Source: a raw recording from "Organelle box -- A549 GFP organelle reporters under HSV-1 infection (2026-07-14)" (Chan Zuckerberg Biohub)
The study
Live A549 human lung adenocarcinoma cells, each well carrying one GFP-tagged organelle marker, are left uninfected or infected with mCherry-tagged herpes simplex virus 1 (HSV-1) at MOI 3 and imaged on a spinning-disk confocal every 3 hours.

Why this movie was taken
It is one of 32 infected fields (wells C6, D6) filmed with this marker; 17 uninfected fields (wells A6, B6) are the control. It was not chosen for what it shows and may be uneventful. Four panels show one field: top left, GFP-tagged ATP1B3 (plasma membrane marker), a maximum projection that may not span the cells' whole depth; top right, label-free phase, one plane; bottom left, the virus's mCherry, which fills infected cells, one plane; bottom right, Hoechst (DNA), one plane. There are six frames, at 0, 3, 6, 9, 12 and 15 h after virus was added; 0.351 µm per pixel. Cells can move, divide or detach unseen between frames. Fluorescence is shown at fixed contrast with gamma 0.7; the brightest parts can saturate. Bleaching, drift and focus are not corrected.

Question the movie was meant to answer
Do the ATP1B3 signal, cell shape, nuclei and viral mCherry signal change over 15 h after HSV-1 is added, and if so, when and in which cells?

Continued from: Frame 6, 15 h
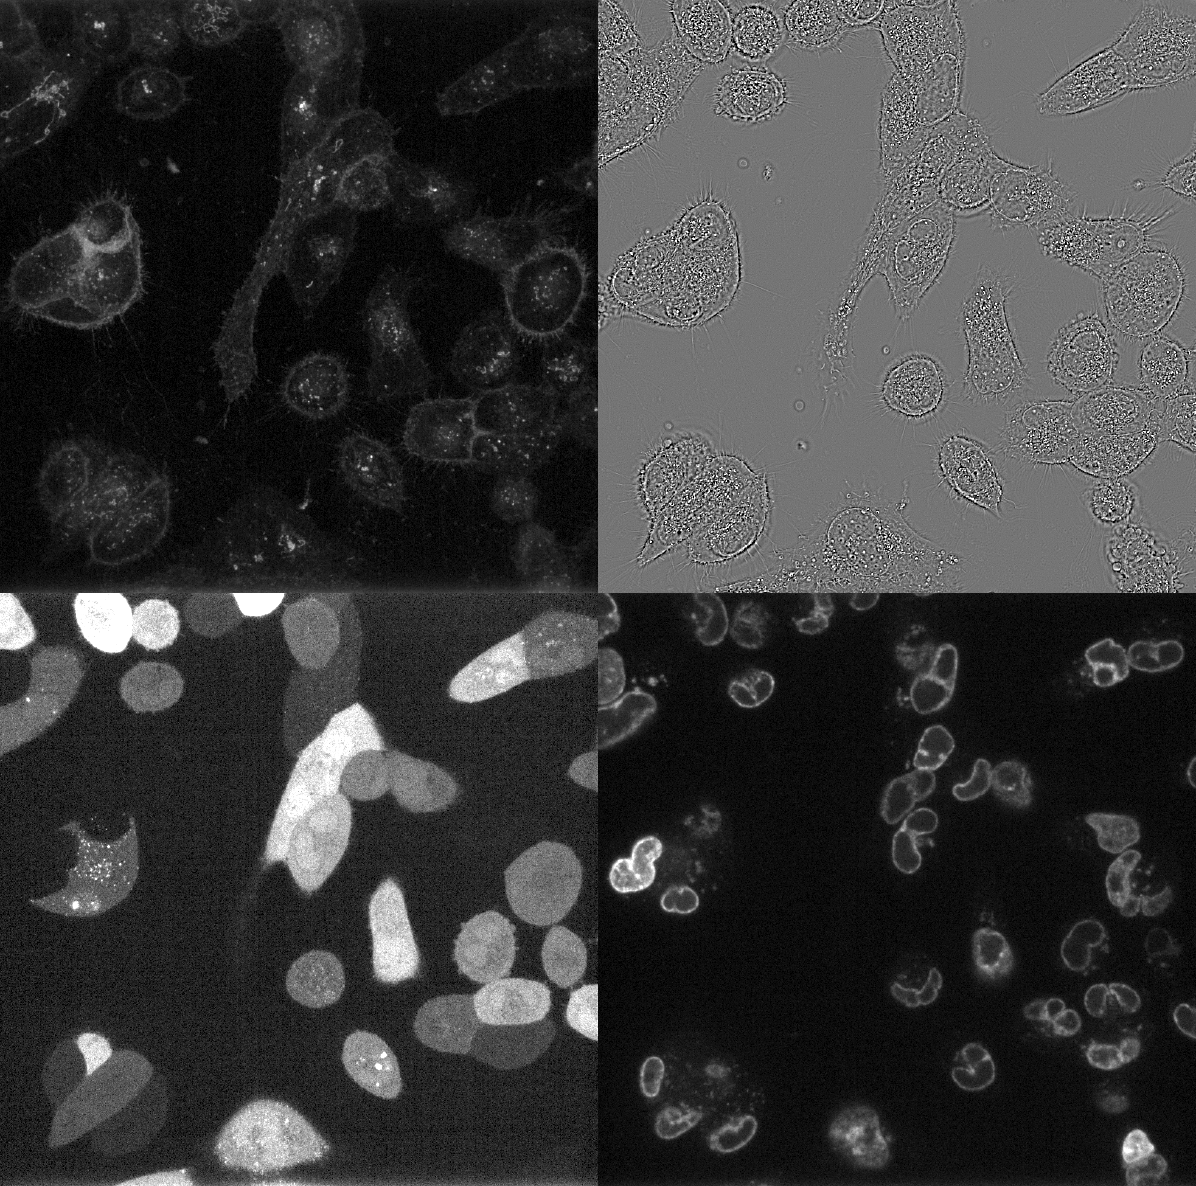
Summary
A549 cells keep a flat epithelial sheet by adhering to substrate and neighbours, and ATP1B3, a Na⁺/K⁺-ATPase subunit, marks their surfaces. HSV-1 expresses genes and replicates its DNA in the nucleus. At 0 h the cells were spread, with mostly oval, textured nuclei and no viral mCherry. By 3 h they were rearranging, new gaps were opening, one cell had rounded and more nuclei were indented, still without mCherry. By 6 h the sheet had split into islands trailing retraction fibres, the first cell was clearly mCherry-positive, and the first Hoechst-rimmed nuclei appeared. By 9 h about twenty cells were positive at varied levels, and several nuclei had clear rims around dark interiors, fitting chromatin displaced by replication compartments. By 12 h most of the field was positive, and by 15 h late starters had joined. Many cells compacted or rounded, but one kept a long process and the bottom cell stayed flat. Cell cover fell from about 80% to 54%. ATP1B3 signal dimmed to about a fifth over cell bodies, while puncta, borders and contacts persisted. Widespread lysis was not seen. Three uninfected fields did the opposite: they closed their gaps, kept dividing and showed almost no rimmed nuclei.

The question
Yes, all four change. mCherry is absent at 0 and 3 h, first detectable at 6 h, then rises asynchronously across most cells from 9 to 15 h; uninfected fields stay dark. Nuclei change from oval and textured (0 h) to indented (3 h) and often rimmed (a few at 6 h, about a third by 12–15 h). Indentation is as common in uninfected fields at 3 h, whereas rims are almost absent there through 15 h. Cells retract from 3–6 h and compact or round from 6 to 15 h, including some without detectable mCherry, while uninfected sheets reach over 90% cover. ATP1B3 over cell bodies falls to about 20% by 15 h here and in two other infected fields, against 46–74% in the three uninfected fields, so bleaching explains only part of it. Infection is therefore the likely cause of the rims, retraction and extra dimming, though the fields come from few wells and focus was not corrected.

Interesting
1. Shape and nuclear change can precede reporter. The first mCherry-positive cell was round at 3 h, before its signal at 6 h; the central round cell and three of the lower-left group compacted while dim or negative and brightened by 15 h. Early viral proteins may weaken adhesion before mCherry accumulates. Confidence: high for the order, moderate for infection as the cause, low for the mechanism. Test: frequent imaging with ICP4 staining, and UV-inactivated virus to separate entry from expression.

2. ATP1B3 is lost beyond bleaching, and diffuse signal falls more than puncta. This need not be a shift inward: puncta were present from 0 h and became fewer, and uninfected cells also gather signal around nuclei as they crowd. Reduced synthesis through viral host shutoff, or removal from the surface, could explain it; in other cells HSV-1's pUL56 removes selected surface proteins [PMC7539533]. Confidence: moderate to high for the loss, low for the cause. Test: surface biotinylation, LAMP1 and Golgi co-staining, and vhs-null and pUL56-null viruses.

3. Touching cells keep sharply different mCherry, as in the lower-left group at 15 h. Neighbours evidently do not share reporter freely, so differences may reflect dose, entry time or cell state, with late cells possibly secondarily infected. Confidence: high for the pattern, low for the cause. Test: vary MOI, and neutralise extracellular virus after entry, alongside an inhibitor of viral DNA replication.

